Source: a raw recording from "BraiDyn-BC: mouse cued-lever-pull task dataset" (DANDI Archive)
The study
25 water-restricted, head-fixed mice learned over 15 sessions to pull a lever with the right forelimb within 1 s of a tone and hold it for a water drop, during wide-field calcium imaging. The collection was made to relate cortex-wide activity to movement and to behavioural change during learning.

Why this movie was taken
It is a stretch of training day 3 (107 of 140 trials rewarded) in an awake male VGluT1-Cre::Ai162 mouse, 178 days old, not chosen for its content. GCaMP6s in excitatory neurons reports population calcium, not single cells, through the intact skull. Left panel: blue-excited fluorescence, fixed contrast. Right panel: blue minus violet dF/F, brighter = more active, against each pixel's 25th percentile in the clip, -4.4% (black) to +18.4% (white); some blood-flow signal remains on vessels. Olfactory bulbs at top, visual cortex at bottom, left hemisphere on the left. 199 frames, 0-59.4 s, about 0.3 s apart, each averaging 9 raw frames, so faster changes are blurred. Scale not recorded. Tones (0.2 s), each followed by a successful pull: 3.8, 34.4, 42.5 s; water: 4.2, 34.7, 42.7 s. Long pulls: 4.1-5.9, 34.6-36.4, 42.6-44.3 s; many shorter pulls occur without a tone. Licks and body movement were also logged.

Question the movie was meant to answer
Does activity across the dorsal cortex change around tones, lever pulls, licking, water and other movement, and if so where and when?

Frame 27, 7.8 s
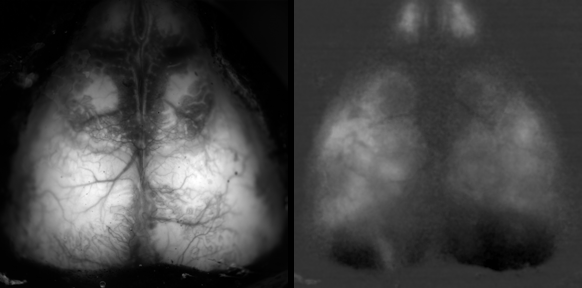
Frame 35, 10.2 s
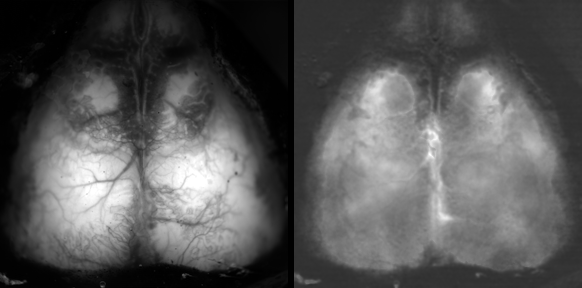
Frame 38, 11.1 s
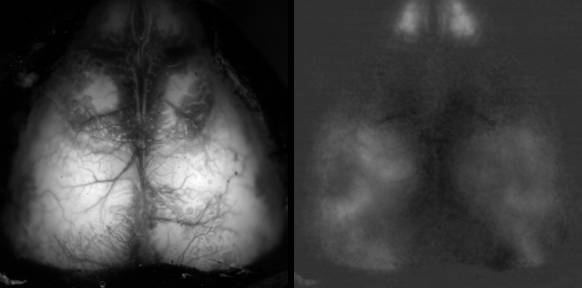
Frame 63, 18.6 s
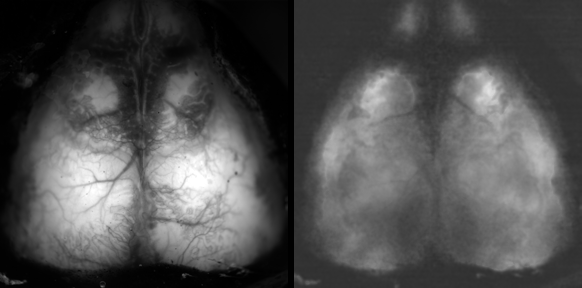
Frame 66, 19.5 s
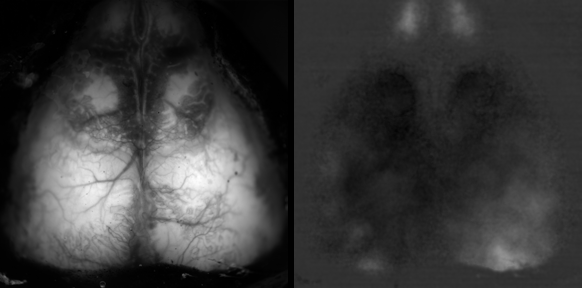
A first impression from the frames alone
Visual troughs are repeatedly followed about 1.5-2 s later by visual flares, like a slow rebound cycle. Frames: probable visual cortex is low at 7.8, 11.7, 28.8, 32.1, 37.5 and 53.7 s, and at least one side is raised or strongly bright at 9.3, 13.5, 30.3, 33.9, 39.0 and 55.8 s. At 32.1 and 33.9 s much the same paired posterior patches change sign. The notes treat suppression after movement and the flares as separate events, but one slow cycle could link them. Inference: a post-movement drop in drive followed by recovery of visual excitability, or an arousal or eye-movement cycle. The flare at 33.9 s comes with no logged pull, so the next pull is not needed. Caveats: the pairs were picked by eye, the trough at 42.3 s has no comparable visual-only flare after it, and a repeated bout cycle alone could produce such a delay.

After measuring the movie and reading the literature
Visual dips and flares show no special cycle
In one minute of imaging, the visual part of a mouse's cortex dims and brightens repeatedly, but the dim-to-bright delay is no more regular, and flares after dips no more frequent, than in randomised traces with the same slow fluctuations, so a rebound cycle is not shown.

What could not be tested comes first: eye position, pupil, face motion, the violet channel and the rest of the session were not available, so no cause of the flares is shown.

The patches are real. Posterior cortex falls to about -1 to -4% in five of the six named troughs (37.5 s is weak) and rises to 4-16% on at least one side in all six named flares. What fails is the link. Thirteen troughs picked by rule are followed by a first peak anywhere from 0.6 to 3.0 s later, a spread no tighter than in shuffled traces (0.65 against 0.70 s, p 0.38). Flares 1.5-2.1 s after troughs occur after 47-60% of them, against 48-53% in shuffles, and flares are at least as common at the same interval before. There is no significant periodicity. None of five other movies shows it consistently. Some measures lean towards the claim: mean level reached p 0.01 at one of four trough definitions, and the left side alone p 0.016 against 0.56 on the right. With 13 troughs a weak effect cannot be excluded.

I first thought the mouse's pull rhythm (one per 3.75 s) explained the delay, since all six named flares come within 0.8 s before a pull, including the one at 33.9 s that was offered as free of pulling. Counting by rule weakened this. Eight of 13 troughs follow a pull end by 1-2 s (p 0.027), but only 4 of 13 flares precede a pull by under 0.9 s (shifted mean 3.85, p 0.54), and a pull model is borderline (p 0.06). Trough timing was not significant in four other clips. So movement contributes to this mouse's dips in this clip, and the rest looks like irregular slow fluctuation. After pull-locked responses are removed, no rebound remains beyond shuffles (z 0.26 against 0.19, p 0.33).

The source was recorded in darkness and notes that primary visual cortex around pulls follows pupil dilation; it reports no trough-to-flare delay in the text read. The nearest paper opened, PMC9671502, already warns that slow oscillations can be imposed by repeated pulls. Nothing is left as an established new result. Visual-only flares before pulls (6 of 8 here, p 0.011) were noticed afterwards and were not significant in four other clips.

The deciding test is the full session with pupil, eye, face and violet signals: trough-triggered averages should exceed pull-preserving shuffles if a rebound exists.

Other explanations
1. Intrinsic post-suppression rebound with its own delay: about 5%. For: the borderline mean-level results. Against: high before as well as after troughs, flare fraction and lag spread at shuffle level, 0 of 5 other clips. Clip power is low (13 troughs), so a weak effect is not excluded.
2. A pull-bout cycle alone, giving dip after one bout and flare before the next: about 15%. For: 8 of 13 troughs 1-2 s after pull ends (p 0.027). Against: flares 4 of 13 before pulls (p 0.54), model p 0.06.
3. Eye-movement or arousal drive of individual flares: about 35%, compatible with the main account, untested. For: one-sided flares at 33.9 and 39.0 s in darkness with a light shield; saccades drive V1 without retinal input. Against: no eye data here.
4. Blood flow or brain motion as sole cause: about 5%, not excluded because the violet channel was not available. Against: fast, localised rises with S1 low.
5. Stray light: unlikely, recorded in darkness; not directly tested.

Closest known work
PMC9671502 (opened, passages), the nearest: wide-field calcium imaging of self-initiated lever pulls. Same: multi-second cortical fluctuations around repeated pulls; states that such oscillations are 'likely enforced by repetitive and stereotyped recent lever pulls'. Differs: emphasis on limb and motor cortex; visual cortex decoded pulls latest. Nothing is left as established new here.
PMC5883328 (opened, passages): biphasic V1 voltage change with locomotion. Differs: depolarisation then hyperpolarisation, no later flare.
PMC9534749 (opened, passages): non-visual V1 responses to saccades. Differs: spiking units, no seconds-long cycle.
PMC12307678 (opened): VISp resembles pupil time course around pulls.
PMC5946730, PMC7758730: search abstracts only, not opened.

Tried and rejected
My own first explanation, that flares are fixed to the next pull, failed its rule-based test (4 of 13, p 0.54) and was narrowed. Also run: trough-triggered averages for left, right, mean, S1 and S1-regressed visual traces; four trough definitions in six movies; pull models with shift nulls and cross-validation, pull-preserving shuffles and lag-spread test in five movies (VG1-GC#109 left out, few discrete pulls). Positive control: circular shifts detect the post-pull visual and S1 rise in this clip. In the resting clip the visual pull model is strong (R2 0.58, p<0.01), yet troughs do not cluster 1-2 s after pulls (1 of 8). Pre-pull visual-minus-S1 difference (shift p 0.005, Wilcoxon p 0.15) not relied on, because S1 is low before pulls.

Processing: 0.3 s averaging cannot invent a 1.5-2 s lag but rounds it. Baseline at each pixel's 25th percentile shifts levels, not timing. Choosing minima raises neighbouring values by itself, which the shuffles measure. A 60 s excerpt gives few events and could by chance show six such pairs. ROIs were drawn by eye.

